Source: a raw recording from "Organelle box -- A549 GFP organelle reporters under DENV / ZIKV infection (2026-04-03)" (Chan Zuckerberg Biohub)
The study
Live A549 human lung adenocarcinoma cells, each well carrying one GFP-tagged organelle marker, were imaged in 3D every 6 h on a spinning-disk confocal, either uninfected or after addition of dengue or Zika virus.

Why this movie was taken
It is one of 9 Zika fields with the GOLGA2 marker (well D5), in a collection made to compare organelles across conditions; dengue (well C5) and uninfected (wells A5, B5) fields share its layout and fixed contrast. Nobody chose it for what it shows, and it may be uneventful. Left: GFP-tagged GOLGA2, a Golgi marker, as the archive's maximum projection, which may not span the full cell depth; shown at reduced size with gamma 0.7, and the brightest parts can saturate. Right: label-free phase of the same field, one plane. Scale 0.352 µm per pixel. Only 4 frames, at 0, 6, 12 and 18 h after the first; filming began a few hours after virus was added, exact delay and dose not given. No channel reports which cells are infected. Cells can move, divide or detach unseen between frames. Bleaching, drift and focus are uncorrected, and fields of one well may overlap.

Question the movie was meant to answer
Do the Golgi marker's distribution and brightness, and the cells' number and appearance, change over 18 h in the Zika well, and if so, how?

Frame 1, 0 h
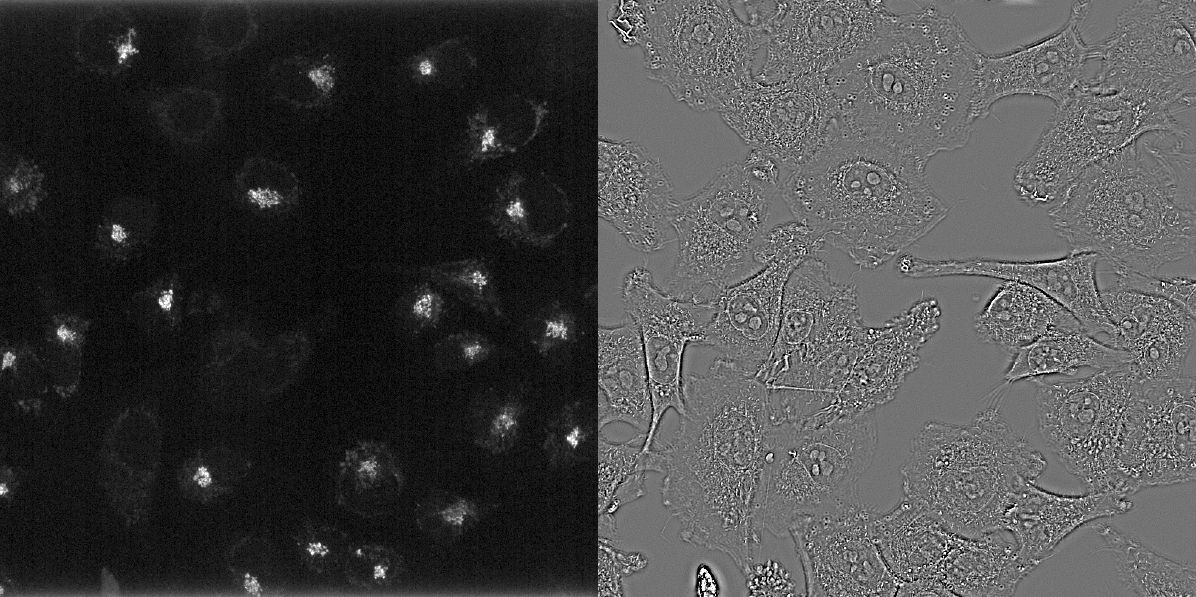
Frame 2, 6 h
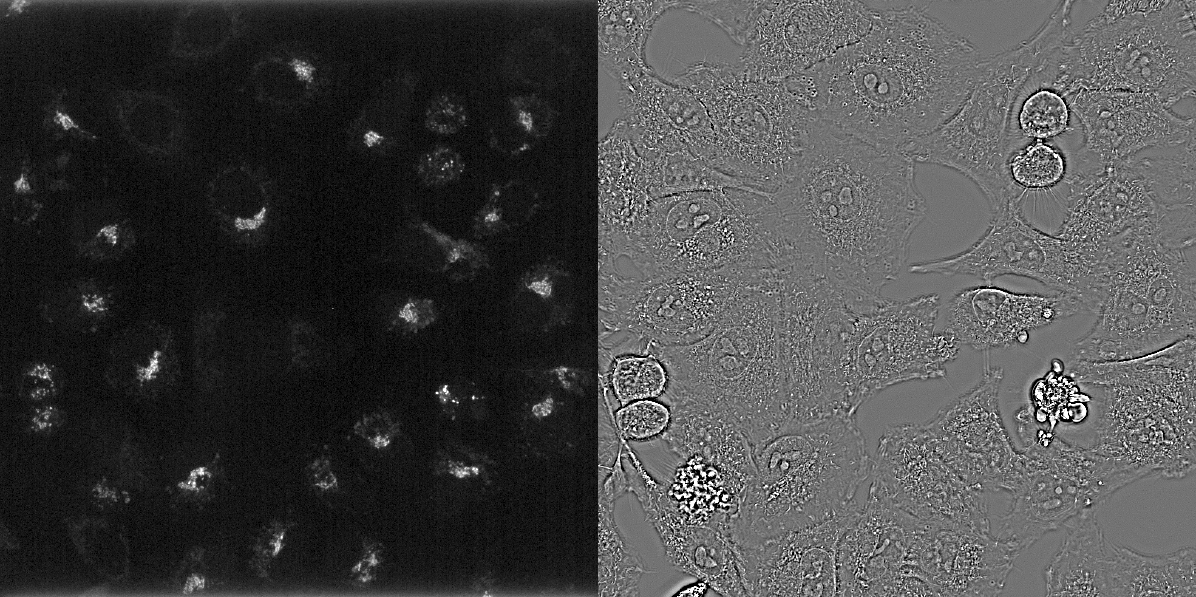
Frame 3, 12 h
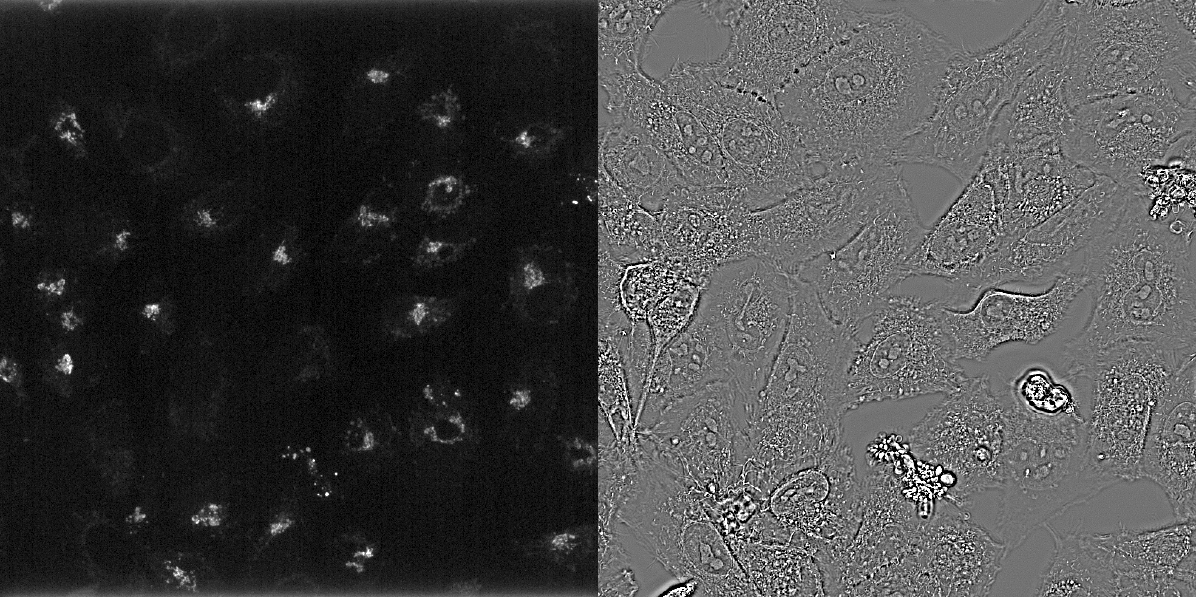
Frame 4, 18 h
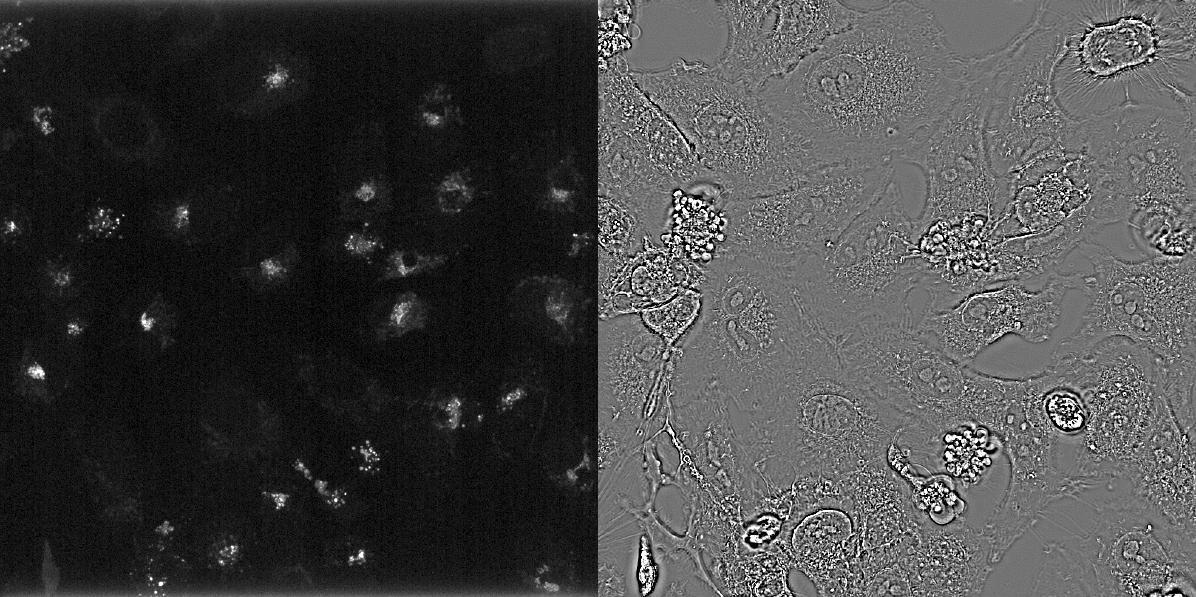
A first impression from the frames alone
In a few living cells the Golgi forms a ring around a patch of cytoplasm beside the nucleus. At 12 h two cells carry GOLGA2 as a ring about 10 µm across instead of a knot. One ring has a bright patch inside. At the same place at 18 h a looser, more filled ring remains in a cell that is retracting, with its nucleus beside the ring. Earlier notes report similar rings in a second Zika field and none in three uninfected fields. From other work, Zika gathers ER into juxtanuclear factories bordered by GM130, so the Golgi is probably draped around such a compartment. No viral marker shows this. Centrosome-centred spreading, a large vacuole or a post-mitotic reassembly form could give the same shape.

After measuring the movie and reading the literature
Golgi rings beside the nucleus, Zika well
In about nine cells across three fields of one Zika-treated well, two of which overlap, the Golgi formed a ring around a patch of cytoplasm beside the nucleus; this resembles the Golgi around the Zika replication compartment already described in fixed cells, but infection was not tested here.

What cannot be tested comes first: no channel shows virus, ER or centrosome, only a projection is available, and there is one Zika well. Whether ring cells are infected, and what fills the ring, is inference.

The rings are real. A549 Golgi is normally a compact knot beside the nucleus. At 12 h two cells carry GOLGA2 as rings about 10.6 and 9.2 µm across; a smaller third was missed. Ring A has a bright inner patch and persists, looser, at 18 h beside its nucleus. Ring B is gone. Field ZIKV_5 overlaps this one by a constant 423-pixel shift and shows both rings in a separate exposure, though A is weaker there. Exposure noise is excluded; a loop made by projecting Golgi at different depths is not.

ZIKV_7 does not overlap and has three ring cells. In two, a smoother zone bordered by granules sits against the nucleus, and one seems to go from knot at 6 h to ring at 12 and 18 h. Of 40 detector hits scored with labels hidden, 13 were clear rings, about nine cells, all in Zika fields at 12 or 18 h. Without the overlapping field: 9 of 142 Golgi object-frames, 0 of 106 uninfected (nominal p 0.011), and 0 of 120 in the same Zika fields at 0 and 6 h (p 0.004).

Several measurements go against a firm reading. Neither 12 h (p 0.076) nor 18 h (p 0.13) alone separates Zika from uninfected. Dengue does not differ from Zika (0 of 48, p 0.11; 14 of 142 vs 2 of 48 with partial rings, p 0.37). A smooth centre at the Golgi is not commoner in Zika overall (phase ratio 0.98 vs 0.93 uninfected). Faint or small pasted rings were recovered in only 8 of 24 trials, so absence elsewhere is not secure.

The best explanation, at about 0.55, is Golgi draped over a Zika juxtanuclear compartment. PMC8699624 describes GM130 on the surface and/or core of Zika viroplasms in fixed astrocytoma cells, matching a ring with a bright core. PMC13288479 places Zika vesicle clusters beside the nucleus in A549.

The main rival is division. A dividing pair lay at ring A's place at 6 h, its likely sister has a partial ring, and a likely daughter of a second pair shows a small rosette at 12 h. General stress is also open. No division was seen before the persistent ZIKV_7 ring, but 6 h gaps could hide one.

No paper accompanies the record. The arrangement is known; at most this is a live A549 example.

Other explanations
1. Post-mitotic reassembly, about 0.17 overall, perhaps 0.35 for ring A. For: a dividing pair lay at A's place at 6 h; the other likely daughter has a partial ring at 12 and 18 h; and in a second dividing pair a likely daughter has a small rosette at about (70,320) at 12 h, compact by 18 h. Against: A is still a ring at 18 h, and no division was seen before the persistent ZIKV_7 ring, though 6 h gaps could hide one. Division in uninfected cells could not be followed: no pair with a later frame was found in the opened uninfected fields.
2. General stress, aggresome or early death, about 0.15. For: coarse granules, A retracts at 18 h, one ZIKV_7 ring adjoins dying cells; clustering of Zika vesicles in A549 is aggresome-like (PMC13288479). Against: no clear ring in one dengue field with dying cells; small sample.
3. Vacuole or neighbour displacing Golgi, about 0.06; plausible for the small sharp hole, unlikely for A and B.
4. Chance hole in a scattered Golgi, projection overlap, or a well-to-well difference, about 0.07. Dengue and uninfected have partial rings.
5. Nuclear outline: excluded for A and B; such hits were set aside in the sheet (#6, #19, #30).

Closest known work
NEAREST: PMC8699624 (opened at matched passages). Zika-infected SNB19 cells, fixed, 24 h: toroidal viroplasm beside a bean-shaped nucleus; GM130 (= GOLGA2) goes from one unit to a more dispersed structure on the viroplasm surface and/or core (caption of Fig. 3g', figure not seen). Same: protein, geometry, bright core. Different: astrocytoma, fixed, viral stain; here A549, live, no viral stain. Dengue compartments are slower there (48 h), so zero clear rings in dengue is expected and not decisive. Left as new: only a possible live view in A549.
PMC13517270 (opened at matched passages): same GM130 pattern in Zika infection; NS3 alone drives a similar structure.
PMC13288479 (opened at matched passages): Zika vesicles cluster at the microtubule organising centre in A549 inside a vimentin cage; Golgi not in the passages returned.
PMC10754076 (opened at matched passages): live main replication compartments; passing Golgi mention.
PMC7290758 (opened at matched passages): uninfected RPE1 Golgi compact in G1, largely encircles the nucleus in G2; around, not beside, the nucleus.
PMC8435300 (search listing only): Golgi barely visible by EM in Zika-infected glioblastoma cells.

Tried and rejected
First detector setting returned zero everywhere, including visible rings, so it was discarded, checked and loosened. Without a rim criterion it fires on background in every field at similar rates, so one was added; I chose the settings after seeing the rings. Raw hits at 12+18 h: Zika 9, 7, 9; dengue 3; uninfected 2, 0. Pasted rings in uninfected frames: A, third ring and one ZIKV_7 ring 24/24 each, B 20/24, small or faint rings 8/24 each; pasted only into dark areas, which is easier than a real cell. ZIKV_5 rejected as an independent replicate because of overlap. A general phase difference at the Golgi was tested and not found.

